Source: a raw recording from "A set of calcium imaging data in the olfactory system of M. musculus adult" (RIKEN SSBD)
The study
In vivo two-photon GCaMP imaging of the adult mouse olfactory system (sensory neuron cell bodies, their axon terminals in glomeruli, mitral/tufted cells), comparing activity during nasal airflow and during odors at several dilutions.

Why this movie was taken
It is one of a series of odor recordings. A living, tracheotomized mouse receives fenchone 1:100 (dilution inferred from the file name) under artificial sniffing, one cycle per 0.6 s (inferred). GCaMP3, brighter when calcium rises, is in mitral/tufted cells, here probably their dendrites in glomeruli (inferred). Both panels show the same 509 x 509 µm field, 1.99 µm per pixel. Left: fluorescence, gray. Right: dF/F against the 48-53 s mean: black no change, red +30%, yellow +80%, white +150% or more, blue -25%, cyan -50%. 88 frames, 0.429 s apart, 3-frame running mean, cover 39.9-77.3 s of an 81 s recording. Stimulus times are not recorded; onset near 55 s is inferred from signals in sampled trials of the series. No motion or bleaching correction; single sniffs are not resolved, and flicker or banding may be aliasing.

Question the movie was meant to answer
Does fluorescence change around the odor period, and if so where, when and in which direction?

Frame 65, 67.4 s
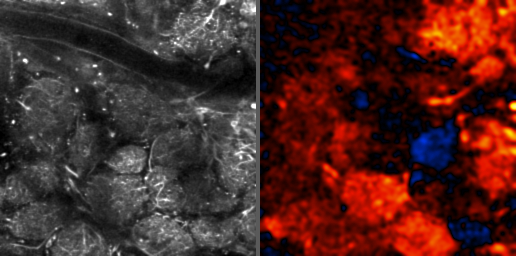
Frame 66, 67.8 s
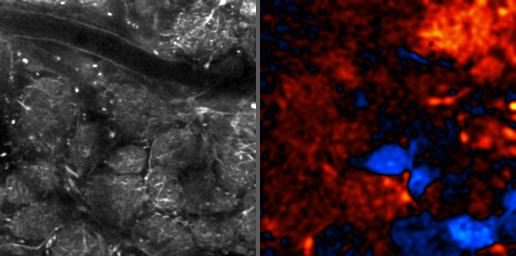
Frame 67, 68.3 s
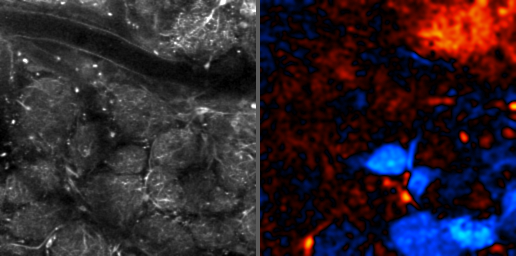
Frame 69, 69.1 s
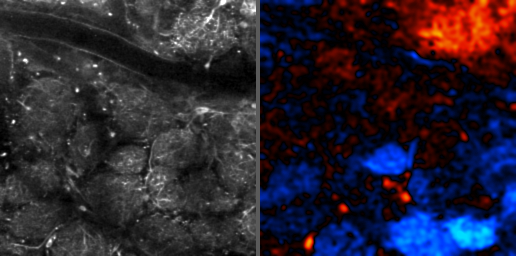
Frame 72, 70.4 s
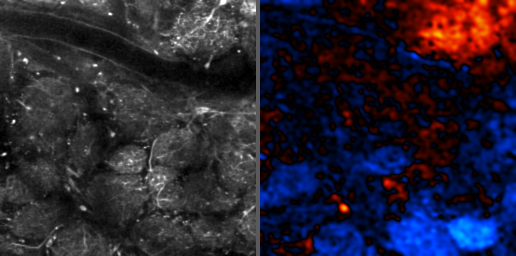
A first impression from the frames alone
Undershoot after the presumed odor end follows earlier airflow-paced flutter, not odor excitation. Seen: at 67.4-69.1 s several tufts fall about 20-40% below their airflow-only level. The deepest fall is in a lower-edge tuft that was only modestly excited, while the large tuft, one of the most strongly excited, returns only to near baseline. Notes: the sinking tufts had the clearest flutter before the odor and the large tuft almost none. Inference: a widespread loss of drive (lingering inhibition or sensory fatigue) may show only where airflow already sustained calcium. The undershoot would then read out each glomerulus's tonic airflow drive. Recovery times also differ between tufts and do not rank with depth, so the release is local.

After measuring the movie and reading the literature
Glomeruli paced by airflow sink after odor ends
When a roughly 12-second odor ended, all 7 smell-center regions measured that were both pulsing with plain airflow and excited by the odor fell clearly below their resting signal in all 3 trials, while 5 weakly pulsing regions dipped little and one strongly pulsing region that the odor had suppressed did not dip; the cause is untested.

Without odor, artificial sniffing already drives part of this glomerular field. Several mitral/tufted tufts flicker near 0.28 cycles per frame, the alias expected of a 0.6 s sniff cycle, and within a single tuft the phase shifts with scan row about as predicted. Between tufts the shift is only half the prediction, so their timing may also differ biologically. The flutter is best read as airflow-paced calcium.

At the inferred end of fenchone, near 67 s, the lower-edge, small bright and dendrite-base tufts drop below their airflow-only level, 18-36% in the display's own dF/F. The large tuft, the most strongly excited of those measured, returns almost to baseline. Two repeat trials agree. The first reader's observation holds.

By count, 7 of 7 regions that were airflow-paced and odor-excited fall in 3 of 3 trials; 5 of 5 weakly paced, excited regions dip little, though one with almost no flutter reaches 8-14%; and 0 of 1 paced but odor-suppressed region falls. Among the 12 excited regions depth follows flutter (rho 0.82), not peak excitation (0.05).

Results against the reading matter. Brightness tracks undershoot nearly as well (0.76), and flutter beats it by region only marginally (p 0.066). When suppressed and unexcited regions are included, brightness does better. Flutter wins clearly in small blocks, even resampled by patch, but only among excited blocks, a set chosen after the data were seen. Tonic activity and brightness may be one property.

The interpretation needs two corrections. Pacing alone is not enough: the suppressed glomerulus had calcium to lose, since it fell about 28% during odor, yet rose to baseline or slightly above at odor end. That condition rests on one glomerulus, so the loss is not shown to be field-wide. Second, flutter continues around the trough in the small bright and base tufts and about halves in a lower-edge tuft; silence of the airflow input is not a general account.

The simplest inference is that excited channels or their local circuits are fatigued or inhibited for seconds, and the fall is large only over tonic calcium. Half-recovery ranges from about 1 s to more than 5 s and does not follow depth. Sensory and bulbar causes are untested, because airflow-off, other odors and odor durations are missing.

The nearest opened paper, PMC13116878, shows airflow-driven, glomerulus-specific baselines; fatigue after long odors (PMC4585128) is also in print. The link to post-odor undershoot was not found, but the likely source, Iwata 2017, could not be read. One field, one odor and three trials make this a lead, not a rule.

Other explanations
1. Resting brightness or tonic calcium, rather than airflow pacing, sets the room to fall (about 0.3). For: rho 0.76 with undershoot in 12 excited regions, and the better predictor in 14. Against: blocks favor flutter, interval excluding zero, brightness interval including it; L2 is dim (41) yet falls about 20%. The two may be one variable.
2. Undershoot scales with the glomerulus's own excitation (about 0.05). Rho 0.05 in 12 excited regions. Over all 15 rho is 0.52, which fits excitation as a yes/no condition.
3. Lateral inhibition outlasting the odor (about 0.1). For: LR's late odor response sinks to +0.19, +0.11, -0.06. Against: the suppressed glomerulus is released at once.
4. Nasal-flow change at odor switch-off (about 0.05). It predicts falls in every paced glomerulus, including the suppressed one, which rises; flutter persists in SB and base.
5. Motion, focus, bleaching, display or averaging (under 0.05). Drift is at most about 0.4 pixel, neighbors differ in sign, signals recover; offsets do not remove it. The 3-frame mean blurs over 1.3 s and weakens flutter by the same factor everywhere; it cannot make a multi-second fall below baseline. The excerpt (39.9-77.3 s) hides later recovery only.

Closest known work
Nearest: PMC13116878, opened at passages. Glomeruli have stable, differing basal calcium partly driven by airflow; it cites Iwata 2017 for airflow responses. Same: glomerulus-specific airflow-driven baseline. Differs: awake mice, ratiometric indicator, minutes-long odor, no post-odor undershoot in the passages. Left as new: the link, in one field, between airflow pacing and the fall after odor in excited tufts, and its absence in one suppressed glomerulus.
PMC4585128, passages: 30 s of odor reduces later responses for minutes, attributed to sensory neurons. Differs: tests later odor responses, not baseline or pacing.
PMC6597857, passages: detecting suppression with GCaMP depends on baseline activity; some tufted cells respond to clean air. Differs: inhalation-linked, not post-odor.
PMC3578271, passages: odor-inhibited juxtaglomerular cells resume firing at odor end, some with rebound. Resembles the suppressed glomerulus; other cell class.
PMC8578712, passages: tuft suppression as a GCaMP decrease, largely not via presynaptic inhibition. Differs: mainly during odor.
PMC3610170: mitral/tufted calcium predicted from sniffs with habituating amplitude. PMC11908152: concentration series. Neither shows this in the passages.
PMC4219419, PMC8275716, PMC5613225, PMC8127944, opened by keyword only: nothing found.

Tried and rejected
Flutter as noise or motion: rejected for the paced tufts by alias frequency, half-to-half correlation and within-tuft phase gradient; vessel edges also flutter, probably motion. The between-tuft phase slope is only half the prediction.
Undershoot as bleaching, drift, display or averaging: rejected.
Undershoot scaling with peak excitation among excited regions: rejected.
Flutter as sufficient: rejected by one suppressed glomerulus.
Flutter as strictly necessary: rejected for shallow dips, by L4.
Flutter as better than brightness over all regions: not upheld (n 14, partial 0.21 against 0.49).
Total silencing of airflow drive: not supported in SB and base, possible in part in LR and LM.
Unexcited blocks (n 27): no flutter-undershoot relation, rho -0.14.

